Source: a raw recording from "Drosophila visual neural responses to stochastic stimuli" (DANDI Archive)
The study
The authors image neurons of the motion-detection circuit in the optic lobe of living fruit flies viewing visual stimuli. They alter ion channel expression in single cell types to ask how the timing of excitatory and inhibitory inputs bears on the speed tuning of motion detection. Mi1 is one of the excitatory inputs to T4, the direction-selective cells for light edges.

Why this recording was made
It is one of many in a collection that includes control and manipulated flies, and was not chosen for what it shows. This fly (a female) has RNAi against a nicotinic acetylcholine receptor in Mi1. Mi1 neurons express GCaMP6f (grey, brighter when calcium rises), imaged by two-photon microscopy at 930 nm. There is one panel. The clip is an excerpt of about 60 s (raw frames 4707-5486 of 11576); each frame averages 4 raw frames, about 0.31 s, assuming 13 Hz (the series header says 3 Hz, taken to be an error). Faster changes are blurred. Contrast is fixed, with light smoothing. Frames appear already motion-corrected, which can leave black margins and jumps; bleaching is uncorrected. What was shown to the fly during the clip is not stored; horizontal stripes or uniform flicker are probably stray stimulus light. Scale is not recorded and orientation may be rotated or mirrored.

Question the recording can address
Does the fluorescence of the labelled Mi1 neurons change during this minute and, if so, where, when and how uniformly across the field?

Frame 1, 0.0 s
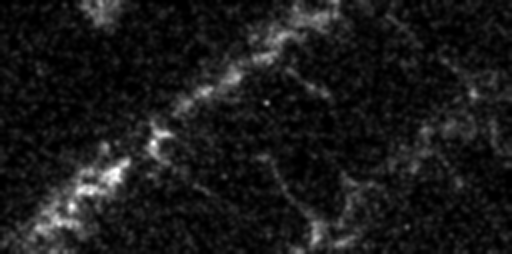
Mi1 neurons are columnar cells of the medulla, roughly one per point in visual space. Other work shows that L1 releases glutamate onto Mi1 and that Mi1's calcium rises when light brightens; the sign inversion needs GluClα chloride channels and also GABA receptors, so it is probably not one simple L1 synapse (PMC6845231). When L1 releases less, Mi1 depolarises, calcium enters its terminals, and cholinergic output in the deep medulla excites T4. Mi1 also receives cholinergic input, probably including L3 and L5, and the RNAi here is meant to weaken one receptor subunit for it. GCaMP6f will show what calcium signals remain, though one fly without its control cannot isolate the knockdown's effect.

In this plane, arbors of many neighbouring Mi1 cells line up as a layer, the bright, clumpy diagonal band; its clumps are probably column-sized arbors. Thin axon-like neurites leave it for fainter arbors on the far side, likely another Mi1 layer, though I cannot say which is proximal. The separate patch beyond the band could be a soma or an obliquely cut arbor.

The neurons hold visible fluorescence now, strongest in one stretch of the band, but a single frame cannot separate rest from response. Uneven brightness may reflect calcium, GCaMP level or how much arbor lies in focus; only changes over time will help decide.

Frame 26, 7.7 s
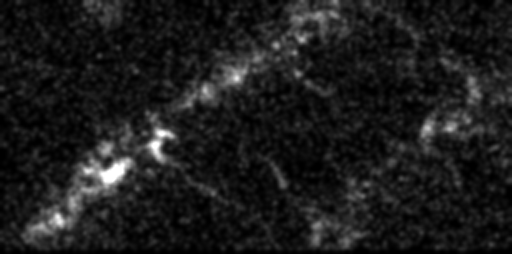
Calcium in the Mi1 arbors probably rises and falls several times, once in a single column and otherwise along much of the band. The band dims within 0.3 s of the start. At 1.5 s the arbor beyond the gap flares to nearly three times its level one frame earlier, while the arbor before the gap and the middle stretch hardly change. After a low at 2.5 s the whole band brightens at 3.1 s, partly rebounds at 3.7 s and is low again by 4.3 s. A slower rise to about 6 s follows, then a dip at 6.8 s and a sharp rise at 7.4 s that leaves both arbors flanking the gap above their starting level at 7.7 s. So neighbouring columns share some changes but not all, as expected if each cell samples its own point in visual space.

The far layer follows in part: its curved process peaks with the band at 3.1 s, and its paired spots brighten near 5.8 and 7.4 s. The lone flare argues against a change in laser power, which would brighten every column. Tissue movement in depth remains a rival, since thin neurites come and go, but the flaring arbor has much the same hooked outline at 1.5 and 7.7 s. Light-driven input through L1, residual cholinergic drive or spontaneous activity could each cause these changes; the stimulus is unknown.

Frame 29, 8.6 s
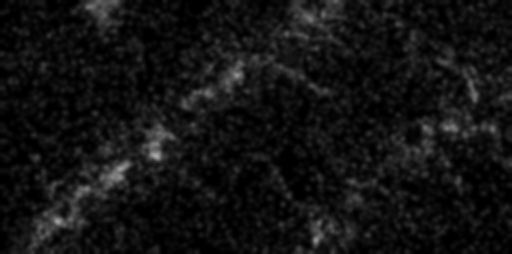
Calcium in the Mi1 arbors probably peaks and then clears quickly along the whole band. Fluorescence climbs further by 8.0 s, most clearly at the band's near end and in the arbors flanking the gap, then drops by 8.3 s and again by 8.6 s. The arbor beyond the gap holds on longest, keeping about three quarters of its peak at 8.3 s when the others have lost a third or more. A fall over about 0.6 s fits channel closure and calcium extrusion, since GCaMP6f itself decays within a few tenths of a second. Nearly simultaneous falls suggest a shared cause such as light dimming over many columns, with L1 inhibition returning; that is a guess.

The far arbors also dim, and the separate patch brightens and fades with the band, so part of this change may be shared calcium or movement in depth. But the sizes differ: the arbor before the gap loses about two thirds of its fluorescence, the middle stretch half and the patch a third, so a uniform loss of light explains this poorly. Some focal shift is likely, since one neurite lengthens while another disappears. Yet the arbor beside the gap dims in place, so movement probably adds to the calcium fall rather than replacing it.

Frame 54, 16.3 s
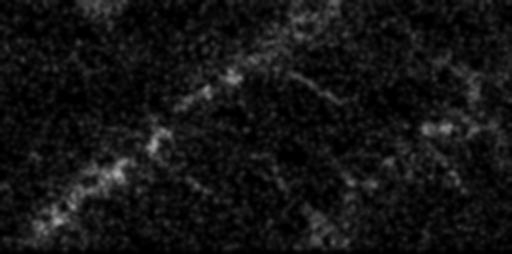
Calcium in the Mi1 arbors probably rises and falls twice more, with different columns dominating each time, and then only weakly. From the low at 8.6–8.9 s the first rise peaks at 9.8–10.2 s and is strongest in the two arbors flanking the gap, above all the one beyond it. The whole band dips at 10.5 s. The second rise, at 10.8–11.7 s, is strongest in the near end, the arbor before the gap and the middle stretch, while the arbor beyond the gap reaches only a little over half its previous level. Nearly the whole band is dim by 12.3 s. Smaller rises follow, at 12.6, 15.1 and 16.0 s, and have faded by 16.3 s.

This change in which column leads weakens my earlier guess of one shared cause such as dimming over many columns; local input to each column, perhaps from a patterned or moving stimulus, fits better. The paired far spots brighten in both larger rises and dim at 10.5 s between them, as expected if they belong to the same cells. Changing neurites and outlines mean that depth movement could mimic some of the difference. If these are calcium signals, the knockdown has not silenced Mi1.

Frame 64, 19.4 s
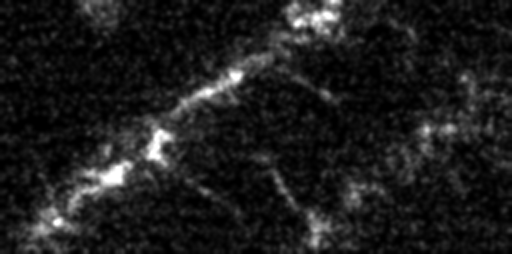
Calcium probably drains to a low level in the Mi1 arbors and then surges along the whole band within about 0.6 s. The band fades unevenly, with a small flicker at 16.9 s and a larger one at 17.5 s in the near end and the arbor before the gap, and is dimmest at 18.5–18.8 s. By 19.1 s it is rising everywhere, and by 19.4 s the near end, the arbors flanking the gap, the middle stretch and the formerly dim far-end cluster are all bright. Such a fast, broad rise fits many columns depolarising together, perhaps as light brightens and L1 inhibition lifts, though spontaneous or residual cholinergic drive remains possible. So columns can also be recruited together, and my earlier preference for purely local input was too strong.

The rise is nearly five-fold in the arbor beyond the gap but only about two-fold in the separate patch, so a change in laser power or detection alone does not explain it. The arbor beside the gap regains its 16.3 s outline but is far brighter, so refocusing alone is also unlikely. The far layer takes part: its lowest arbor and the neurite leading to it brighten strongly and the paired spots nearly double, while the curved process gains least, so calcium probably rises there too, unequally.

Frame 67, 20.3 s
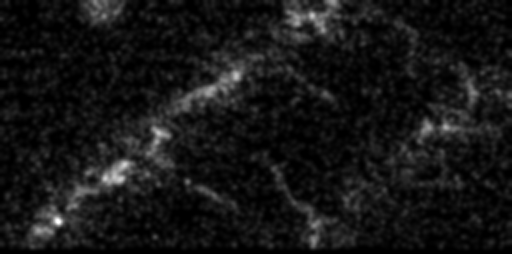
Calcium in the Mi1 arbors is probably falling after the shared surge, and not in step. The two arbors flanking the gap dim by 19.7 s, the one beyond it partly rebounds at 20.0 s, and the middle stretch stays bright through 20.0 s before most of the band drops by 20.3 s. So the columns were recruited together but decline along different courses, as would happen if depolarising drive ended at different moments in each or their calcium clearance differed. The brightest spot at the near end is still prominent at 20.3 s. The decline lasts about 0.9 s, longer than GCaMP6f decay alone is likely to need, so some calcium entry probably continued after the peak.

The far layer follows late: its lowest arbor is brightest at 20.0 s and then loses almost half its fluorescence, while the paired spots ease only slightly. The separate patch holds its brightness and looks fuller and rounder, more like a soma, as the band falls, so lost laser power is unlikely. Some focal drift is likely, since neurites also lengthen. Yet the arbor beside the gap dims while staying recognisable, favouring a real calcium fall there.

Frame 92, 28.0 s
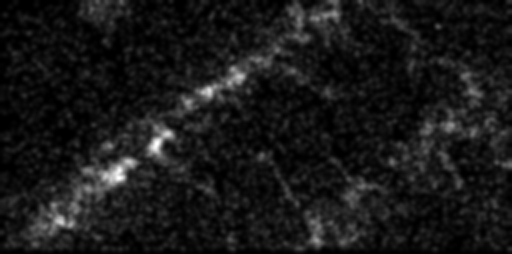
Calcium in the Mi1 arbors probably goes through several more rises, with the arbor beyond the gap repeatedly keeping its own time. The band is dim at 20.6 s and again at 21.5 s, when that arbor has almost vanished. At 21.8 s it flares together with the near end and the arbor before the gap, but by 22.5 s it is faint again while they stay moderately bright. It returns at 24.0–24.3 s, with the far-end cluster and the arbor before the gap peaking at 24.3 s. The whole band is low from 25.5 to 26.2 s apart from a flicker at the near end. At 27.1 s the near end, the arbor before the gap and the middle stretch peak first; after a dip at 27.7 s the arbor beyond the gap becomes the brightest at 28.0 s. Local input to each column, on top of a broader shared drive, could produce this mix.

Depth movement probably contributes: the separate patch fades by 21.5 s, and the arbor beyond the gap looks blurred at 22.8 s. But that arbor has a similar outline at 21.8, 24.0 and 28.0 s, favouring calcium changes there. The far layer joins some of this, with its paired spots bright at 27.1–27.4 s and dim at 25.5 s.

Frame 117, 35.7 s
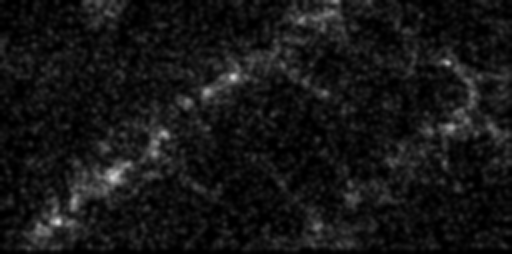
Calcium probably surges in some Mi1 columns while falling in a neighbour, the clearest opposition so far between adjacent columns. Both arbors flanking the gap peak at 28.3 s, and the one beyond it stays bright through 31.1 s, almost vanishes at 31.7 s and returns at 32.0–32.6 s as the near end and far-end cluster brighten. It then fades to a faint mesh by 33.8 s, just as the near end, the middle stretch and the far-end cluster reach their peak and shortly after the arbor before the gap flares at 33.2 s. The middle stretch is the brightest I have seen it. The band dips at 34.2 s, rebounds at 34.8 s and is moderately dim at 35.7 s.

Local light input fits these opposite changes better than a single shared drive, though spontaneous activity is possible. The neurite running from the middle stretch toward the far layer also peaks at 33.8 s, so depolarisation probably spreads along that cell's axon. Focus contributes, since the arbor beyond the gap loses its outline and the separate patch brightens by about half near 33.5 s. But the lowest far arbor and the paired spots are dim at 33.8 s, and the far curved process is clear at 35.7 s, so brighter or weaker laser light explains this poorly.

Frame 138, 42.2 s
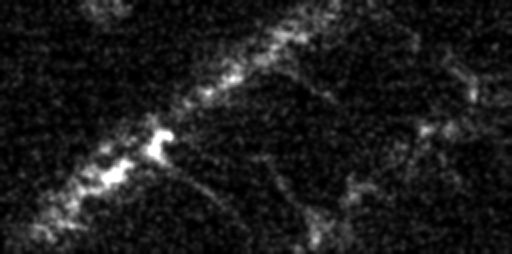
Calcium probably rises in neighbouring Mi1 columns in turn, ending in a flare of the arbor beyond the gap about as bright as its 19.4 s peak. That arbor brightens briefly at 37.5–37.8 s, together with the far paired spots and the lowest far arbor, and fades by 38.2 s. The middle stretch brightens at 40.0 s, eases, then climbs from 40.6 s to a peak at 41.5 s, when the arbor beyond the gap is comparatively dim. By 42.2 s they have swapped: the middle stretch has dimmed, and both gap-flanking arbors and much of the near end are bright. This second reversal between neighbours strengthens the case for column-specific drive, perhaps from patterned light, though spontaneous activity remains possible.

The middle stretch's neurite brightens at 41.2–41.5 s and dims by 41.8 s with its arbor, as expected if depolarisation spreads along one cell. The link is weaker beyond the gap, where the neurite is also visible at 38.8 s with its arbor much dimmer than in the flare. Refocusing probably adds to the flare, because that arbor looks blurred at 41.2 s. But its hooked outline was already recognisable at 35.7 s and far dimmer, favouring calcium entry.

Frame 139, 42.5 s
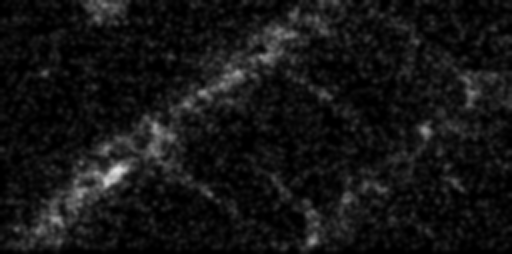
Calcium probably falls in the Mi1 arbors on both sides of the gap, but tissue movement in depth appears to account for part of this drop. Within one averaged frame, the arbor beyond the gap loses more than half its fluorescence, going from a strong flare to a faint mesh without its hooked outline, while the arbor before the gap dims but remains the brightest. The near end dims too, and the middle stretch, already past its peak, loses about a third.

Calcium clearance after channels close could remove much of a GCaMP6f signal in 0.3 s, but so deep a loss is near the limit of the sensor's usual decay. The changed outline, together with a fuller separate patch and altered neurites, points to a shifted focal plane. The far paired spots and the lowest far arbor also lose more than a third, so calcium or focus changes there as well. The separate patch brightens slightly as everything else falls, so lost laser power is unlikely.

Refocusing may therefore have contributed to the 42.2 s flare, which is weaker evidence for column-specific drive than I first took it to be.

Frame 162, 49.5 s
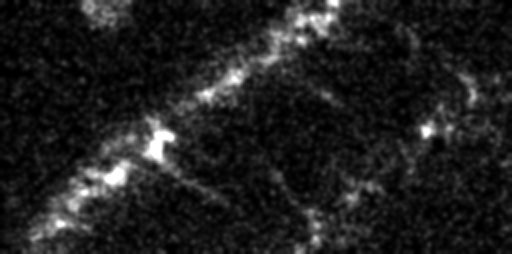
Calcium surges across nearly all the Mi1 columns in view, probably the broadest rise so far and, averaged over the band, slightly stronger than at 8.0 s. The band is at its dimmest yet at 44.9 s, recovers together at 46.2 s and briefly again at 48.0 s, and is low at 46.8 and 48.6–48.9 s. The surge then takes about 0.6 s. The arbor before the gap is nearly at its peak by 49.2 s, while the arbor beyond it almost doubles again by 49.5 s, when the near end, middle stretch and far-end cluster are bright too. Such wide recruitment fits a shared depolarising drive, perhaps light brightening and lifting L1 inhibition over many columns, though the stimulus is unknown and spontaneous activity remains possible.

The arbor beyond the gap shows a similar hook at 43.7 and 48.0 s but is far brighter at 49.5 s, with its neurite clearer, favouring calcium entry spreading into the axon. One far arbor also flares, yet a neighbouring far neurite is fainter than at 46.2 s, arguing against greater laser power. The separate patch brightens too, so a focal shift probably contributes, unless it is a soma sharing the calcium rise.

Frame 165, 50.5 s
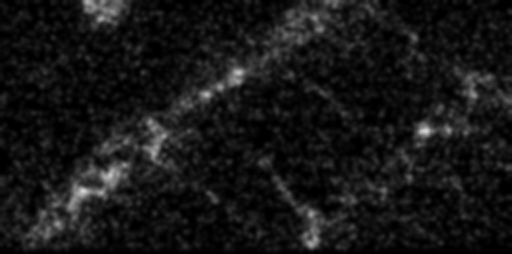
Calcium probably falls across the Mi1 columns after the broad surge, with the arbor beyond the gap holding its peak longest. The arbor before the gap has already dimmed by 49.8 s and partly rebounds at 50.2 s, a flicker that focus could explain. The middle stretch eases by 50.2 s, while the arbor beyond the gap stays near its brightest. By 50.5 s that arbor has lost half its fluorescence and most of the band is dim. Depolarising drive probably lasted longest in that column, so even a shared surge ends at column-specific times.

The collapse within one averaged frame resembles that at 42.5 s, again near the limit of GCaMP6f decay. Its hook is replaced by a faint mesh, so a depth shift probably exaggerates the calcium fall. The lowest far arbor holds its brightness in that frame and the paired spots lose less than the band, arguing against lost laser power. The separate patch stays bright, so it does not share the band's fast fall; a soma with slower calcium, or mostly resting fluorescence, remains possible.

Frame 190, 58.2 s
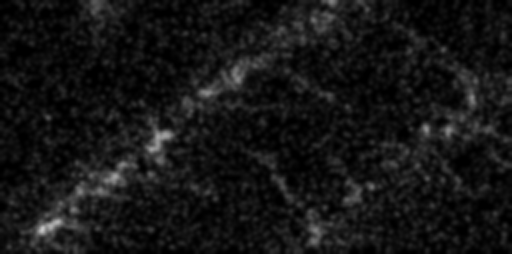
Calcium probably drains from the Mi1 arbors, surges in one column first and then across much of the band, and afterwards returns more weakly. After a partial rebound at 51.1 s, fluorescence falls to a low at 52.9 s. The arbor beyond the gap then leads, more than doubling by 53.5 s and staying bright at 53.8 s while the middle stretch is still dim. At 54.2–54.5 s the near end, the arbor before the gap and the middle stretch catch up as the leader fades, and the far-end cluster hardly joins. So this rise passes between columns rather than being shared, fitting local input such as patterned or moving light, though its source remains unknown. The band is dim at 55.7 s, bright again at 56.0 s, very low at 57.2 s and partly recovered from 57.5 to 58.2 s.

The leading arbor keeps its hooked outline at 53.5 and 53.8 s, which favours calcium over refocusing. The middle stretch's neurite is brightest at 54.5 s with its arbor, as expected if depolarisation spreads into the axon. Several far arbors also brighten, perhaps sharing the calcium rise. The separate patch fades by 51.4 s and stays faint throughout, arguing against greater laser power and against its always sharing the band's calcium.

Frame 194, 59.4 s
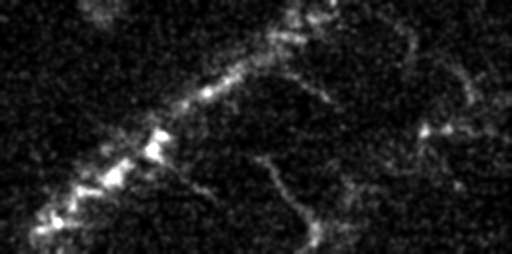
Calcium probably surges across nearly all the Mi1 columns in view, after a brief low. The band fades to its dimmest at 58.8 s, recovers slightly at 59.1 s, then brightens strongly from near end to far end by 59.4 s, most in the arbors flanking the gap. GCaMP6f can rise this fast when channels open together, so a shared depolarising drive fits again, perhaps light lifting L1 inhibition, though spontaneous activity remains possible.

The arbor before the gap keeps much of its 59.1 s outline but is far brighter, favouring calcium entry, and the clearer neurites suggest it reaches the axons. The arbor beyond it changes from a mesh to compact clumps and the separate patch fills out, so focus probably exaggerates the surge. The far layer's curved process is fainter than at 58.5 s, arguing against greater laser power.

Mi1 thus remains strongly active after a minute, but without a control this does not show what the knockdown changed.

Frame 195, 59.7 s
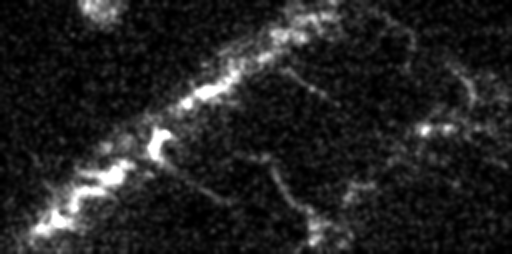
Calcium probably keeps rising across the Mi1 columns, so the surge had not peaked at 59.4 s. Within the band the middle stretch gains most, by more than half, going from a few bright spots to a nearly continuous bright arbor, while the gap-flanking arbors, already bright, rise further along with the near end and far-end cluster. The middle columns thus probably reach high calcium about one averaged frame later, from later or slower depolarising drive. The stimulus is unknown, so spontaneous activity remains possible.

The middle stretch's neurite does not brighten with its arbor, so I see no further spread into that axon. The far layer does rise: the paired spots, the lowest arbor and the curved process all brighten, though less than the middle stretch, as expected if calcium also enters the same cells' other arbors. The separate patch doubles and the hook beyond the gap returns, so depth movement probably contributes, unless the patch is a soma sharing the rise. These unequal gains, and a neurite that does not change, argue against a simple rise in laser power. The patch was also bright at 50.5 s, when the hook was a mesh and the band dim, so focus alone explains the shared rise poorly.

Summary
Mi1 neurons form one columnar unit per point in visual space. Other work shows that brightening lifts L1 input through a sign inversion that needs glutamate-gated and GABA receptors (PMC6845231), Mi1 depolarises, calcium enters its terminals and T4 receives acetylcholine. Here a band of Mi1 arbors probably cycled between low and high calcium all minute, with changes every one to a few seconds. Deep lows came near 18.8, 25.5–26.2, 44.9, 48.9, 52.9 and 57.2 s. Broad surges came at 8.0, 19.4, 42.2, 49.5 and 59.4–59.7 s, when neighbouring arbors brightened together within about a second or less. At other times columns differed: the arbor beyond the gap flared alone at 1.5 s, was nearly lost at 33.8 s while the near end and middle stretch peaked, was comparatively dim at 41.5 s as the middle stretch peaked, and led its neighbours by about 0.6 s at 53.5 s. The middle stretch's neurite often brightened with its arbor, suggesting that depolarisation spread toward the far layer, which rose and fell with the band but less strongly. Light, residual cholinergic input or spontaneous activity could drive this. Depth movement exaggerated some changes, notably at 42.5 and 50.5 s.

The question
Partly answered. Fluorescence clearly changes, repeatedly and across the field, most strongly in the band. The arbor beyond the gap changes most, from almost invisible at 18.8 and 44.9 s to its brightest at 49.5 s; the near end, the arbor before the gap, the middle stretch and the far-end cluster join broad surges. The far arbors and even the separate patch follow with smaller swings. About 70% of the variation is common to all these structures and the rest is local, so the changes are largely shared but not uniform. The shared part could be calcium, focus or both; unequal sizes and opposite changes between columns rule out laser power alone. Recognisable arbors changing brightness favour calcium, but altered outlines show that focus contributes by an unknown amount. Two other knockdown flies, and two flies overexpressing a potassium channel in Mi1, fluctuate by a similar amount, while the one unmanipulated fly, with much denser labelled arbors in view, stays nearly flat. The fluctuation is therefore not unique to the knockdown, and without the stimulus log or matched controls its effect cannot be judged.

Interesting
1. The band shows no dependable rhythm in this minute: its peaks are unevenly spaced, from under 1 s to almost 5 s apart, and its weak tendency to repeat near 4.3 s is no stronger than irregular fluctuation would give. Two other knockdown flies and one potassium-channel fly do cycle about every 10 s, which could reflect a repeating stimulus. Confidence is moderate that no clear rhythm is present here and low for the stimulus link. Traces aligned to the stimulus log, and recordings in darkness, would test it.

2. Neighbouring columns sometimes act alone or in opposite directions, as at 1.5, 33.8 and 53.5 s, yet surge together at other times. Local light input may sit on top of a shared drive, such as wide-field light or neuromodulation. Confidence is moderate for the differences and low for the cause. Volumetric imaging with a calcium-insensitive red marker would remove focus effects; local and full-field flashes would separate the drives.

3. Some far arbors lag or outlast the band: the lowest one peaks at 20.0 s, after the band's 19.4 s surge, and at 50.5 s the paired spots have lost about a quarter of their peak while the arbor beyond the gap has lost more than half. Calcium may clear more slowly or enter separately in that layer. Confidence is low, since focus or different cells could explain it. Imaging both arbors of single labelled Mi1 cells, in knockdown and control flies, would test it.

